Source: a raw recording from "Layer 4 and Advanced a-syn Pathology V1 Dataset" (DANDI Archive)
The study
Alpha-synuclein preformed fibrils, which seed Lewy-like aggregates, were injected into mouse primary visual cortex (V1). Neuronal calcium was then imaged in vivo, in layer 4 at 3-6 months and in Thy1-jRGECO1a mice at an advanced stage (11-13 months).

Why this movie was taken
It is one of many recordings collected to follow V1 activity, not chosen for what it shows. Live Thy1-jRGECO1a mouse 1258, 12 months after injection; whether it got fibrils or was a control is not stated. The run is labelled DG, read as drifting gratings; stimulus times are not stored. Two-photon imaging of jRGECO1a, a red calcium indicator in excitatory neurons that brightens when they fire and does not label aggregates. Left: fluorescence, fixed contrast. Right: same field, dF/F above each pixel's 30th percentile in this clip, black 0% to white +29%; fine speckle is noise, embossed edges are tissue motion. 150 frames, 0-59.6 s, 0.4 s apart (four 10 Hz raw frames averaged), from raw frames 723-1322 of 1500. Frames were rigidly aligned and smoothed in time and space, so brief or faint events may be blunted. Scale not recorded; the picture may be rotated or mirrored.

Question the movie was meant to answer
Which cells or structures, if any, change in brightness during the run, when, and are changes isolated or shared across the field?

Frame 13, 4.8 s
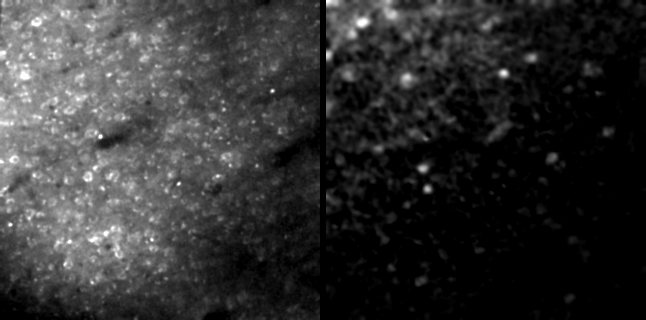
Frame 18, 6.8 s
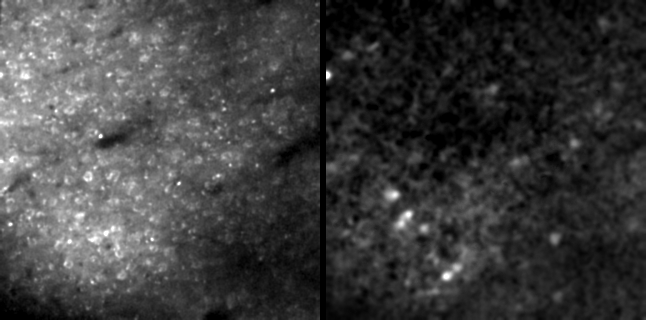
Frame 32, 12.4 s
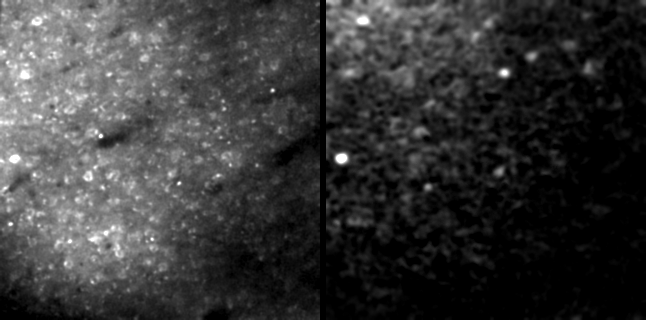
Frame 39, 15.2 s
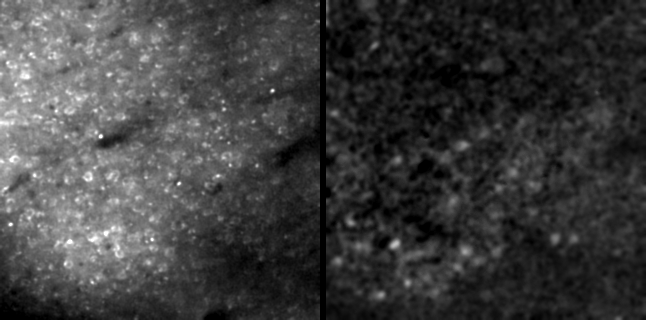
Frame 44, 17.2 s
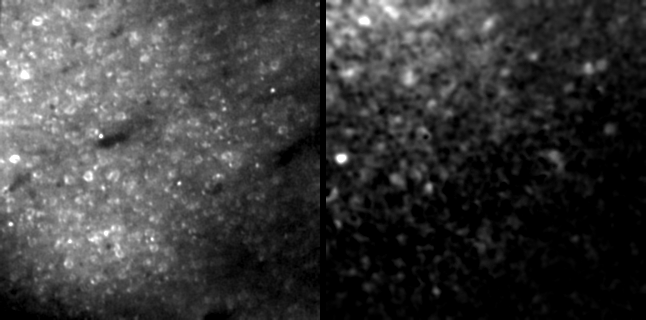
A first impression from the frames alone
Touching neighbours follow different clocks: the upper soma mostly joins the rhythmic pair, the lower soma follows the tissue event. The notes treat these somata loosely as 'a soma' or 'the pair below the vessel'. Their positions separate them. The upper one is lit at 0.0, 8.4, 28.8, 48.8 and 52.4 s, within bouts of the upper-field and left-edge pair. The lower one is lit at 1.6, 12.4, 17.2, 21.2, 25.2, 40.8 and 45.6 s, when the upper-left rise and lower-right fall are under way. Signal passes from a weak upper soma at 16.8 s to the lower at 17.2 s. Both are lit at 4.8 and 32.4 s, and at 32.4 s the rhythmic pair is silent. Because they share almost the same optics and neuropil, the lower cell either has its own event-linked drive (for example movement or arousal) or lies at a depth that one axial shift brings into focus. Functional mixing of adjacent neurons is known in mouse V1; the two-clock reading is inference.

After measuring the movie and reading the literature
Two nearby bright spots, one clock, different triggers
Of two small bright spots in a mouse's visual cortex, about three spot-widths apart, one brightens on nearly every 4-second cycle of the visual run, while the other stands out in all ten whole-field brightness changes, which are themselves tied to the same 4-second cycle; whether that second signal is nerve activity or a focus change is not settled.

The tests that would settle the cause, a z-stack and a record of movement, cannot be run here, and stimulus times are not stored. What follows is solid on timing and open on mechanism.

Two small bright structures below the central vessel do behave differently, but they are not touching neighbours and not on separate clocks. They are about 7 px wide and 20.6 px apart, with ring-shaped cell bodies to either side between them; calling them somata is not shown.

The upper follows the rhythmic pair (r 0.66 and 0.71). The lower ignores its upper-field member (r 0.01) and follows the field event, the upper-left rise with lower-right fall (r 0.83). Relative to its surround, the lower reaches 15-22% in ten of ten event cycles and at most 6% in the other five. In raw brightness the split is nearly but not fully clean: the weakest event window, 5.8%, lies below the largest non-event one, 8.1%. The event keeps a narrow phase of the 4 s cycle and merely skips cycles (vector strength 0.88, p 0.00005). The 4 s rhythm is absent from the same field's spontaneous run, so I infer that it is the grating cycle.

That run registers at r 0.985 and holds one strong event. The upper-field cell is silent; the lower reaches 28.5%, and otherwise stays near or below 5%. So the link repeats once of once, without gratings.

Is it activity or focus? For activity: the lower gains 8.4% absolutely while its surround loses 5.7%, it is brighter on the rise than the fall in nine of ten events at equal whole-field pattern strength, and it did not follow a slow drift that moved the pattern. Against: reference specks mostly dim with the field yet gain 2-8% over the surround, so events include an optical part and the ratio exaggerates. The upper's event gain, 2.6%, is within that range, so I no longer claim it. The pattern is all-or-none and predicts the lower from distant tissue, as an axial twitch would; such motion is known to imitate signals in V1. The lower's size does not track event size (r 0.20). I put real calcium at about 50% and focus shift at 38%.

Processing could contribute: 0.4 s averaging and smoothing blur the order of the two spots, so the upper-to-lower hand-over at 16.8-17.2 s is no more than suggestive. Symmetric smoothing cannot create ten-of-ten locking or the rise-fall asymmetry; neuropil division can inflate amplitude; only a 60 s excerpt was seen.

The result is one pair of spots in one mouse of unknown treatment and says nothing on pathology. Diverse neighbours, movement-responsive cells and stimulus-evoked stereotyped movements are reported. The record does not mention these spots and no source paper was found.

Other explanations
1. Axial shift bringing the lower spot into focus, about 38%. FOR: the pattern from tissue outside a 50-px box is all-or-none (0.89-1.15 in 10 events, -0.06 to 0.08 in 5 others) and predicts the lower (r 0.80 main, 0.66 spontaneous); reference specks dim with the field, so the event has an optical part; z-motion imitates signals in small V1 structures (PMC7318612). The pattern repeats across runs (r 0.66; 0 of 47 shifted nulls as high, but shifted |r| reaches 0.57). AGAINST: hysteresis in 9 of 10, drift probe, absolute rise. The hysteresis could also arise if slow calcium in other cells prolongs the pattern. Not excluded. The run-to-run baseline comparison was uninformative (pattern -0.11). The spontaneous 52 s change, with a silent lower, is no test because its fine map differs (r 0.02).
2. Neuropil-ratio inflation: does explain some of the gain, and may explain all of the upper's event part; cannot explain the lower's absolute rise (about 7% as the sole cause for the lower).
3. In-plane motion (<5%): residual shifts 0.04-0.13 px per event; lower vs shift r 0.16, -0.16.
4. Display clipping (<1%): 0% of lower pixels and 2.5% of upper pixels clipped.

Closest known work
NEAREST: PMC7318612 (opened at passages): z-motion of a few microns changes brightness of small structures in mouse V1 and can imitate responses, including with gratings. Same risk; it used boutons, a structural reference and measured z. Left as new: only this instance, two nearby spots that split between rhythm and event.
PMC9905016 (opened at passages): sounds evoke stereotyped small movements and essentially one-dimensional V1 activity. Same form as a stimulus-locked shared event; differs in stimulus, electrodes and measured movement.
PMC5030095 (opened at passages): 47% of excitatory V1 neurons are locomotion responsive with visual stimuli, 28% in darkness. Here behaviour is unmeasured.
PMC4974656 (opened at passages): nearby mouse V1 cells are diverse, weakly clustered in tuning. No event-linked cell.
PMC6181368 (opened at passages): Thy1-jRGECO1a grating responses and lysosomal build-up, a possible source of specks.
PMC8643497 (opened; only reference-list passages returned): alpha-synuclein cortical imaging; no matching result seen.
PMC8376248 (abstract only): visual-cortex groups active in both spontaneous and evoked conditions.

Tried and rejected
F minus neuropil was replaced by F divided by neuropil, because subtraction makes every bright spot rise when the field dims; raw brightness was then checked as well. Lateral jitter: rejected. Independent event clock: rejected. The 52 s spontaneous change as a counter-example to focus shift: dropped. My earlier reading that the upper clearly has an event part: narrowed after the speck control. In the spontaneous run the upper correlates with the lower (r 0.62) and with the whole-field pattern (0.82, above the lower's 0.66), but its raw rise, 9.7%, barely exceeds its 7.8% elsewhere. Automatic ring diameters were unreliable and not used. Upper-left/lower-right contrast also shows 4 s power in other DG clips (0.39 in 674, 0.24 in 468, 0.12 in 707; 0.00 in spontaneous 713), linking it to run type but not to these spots.

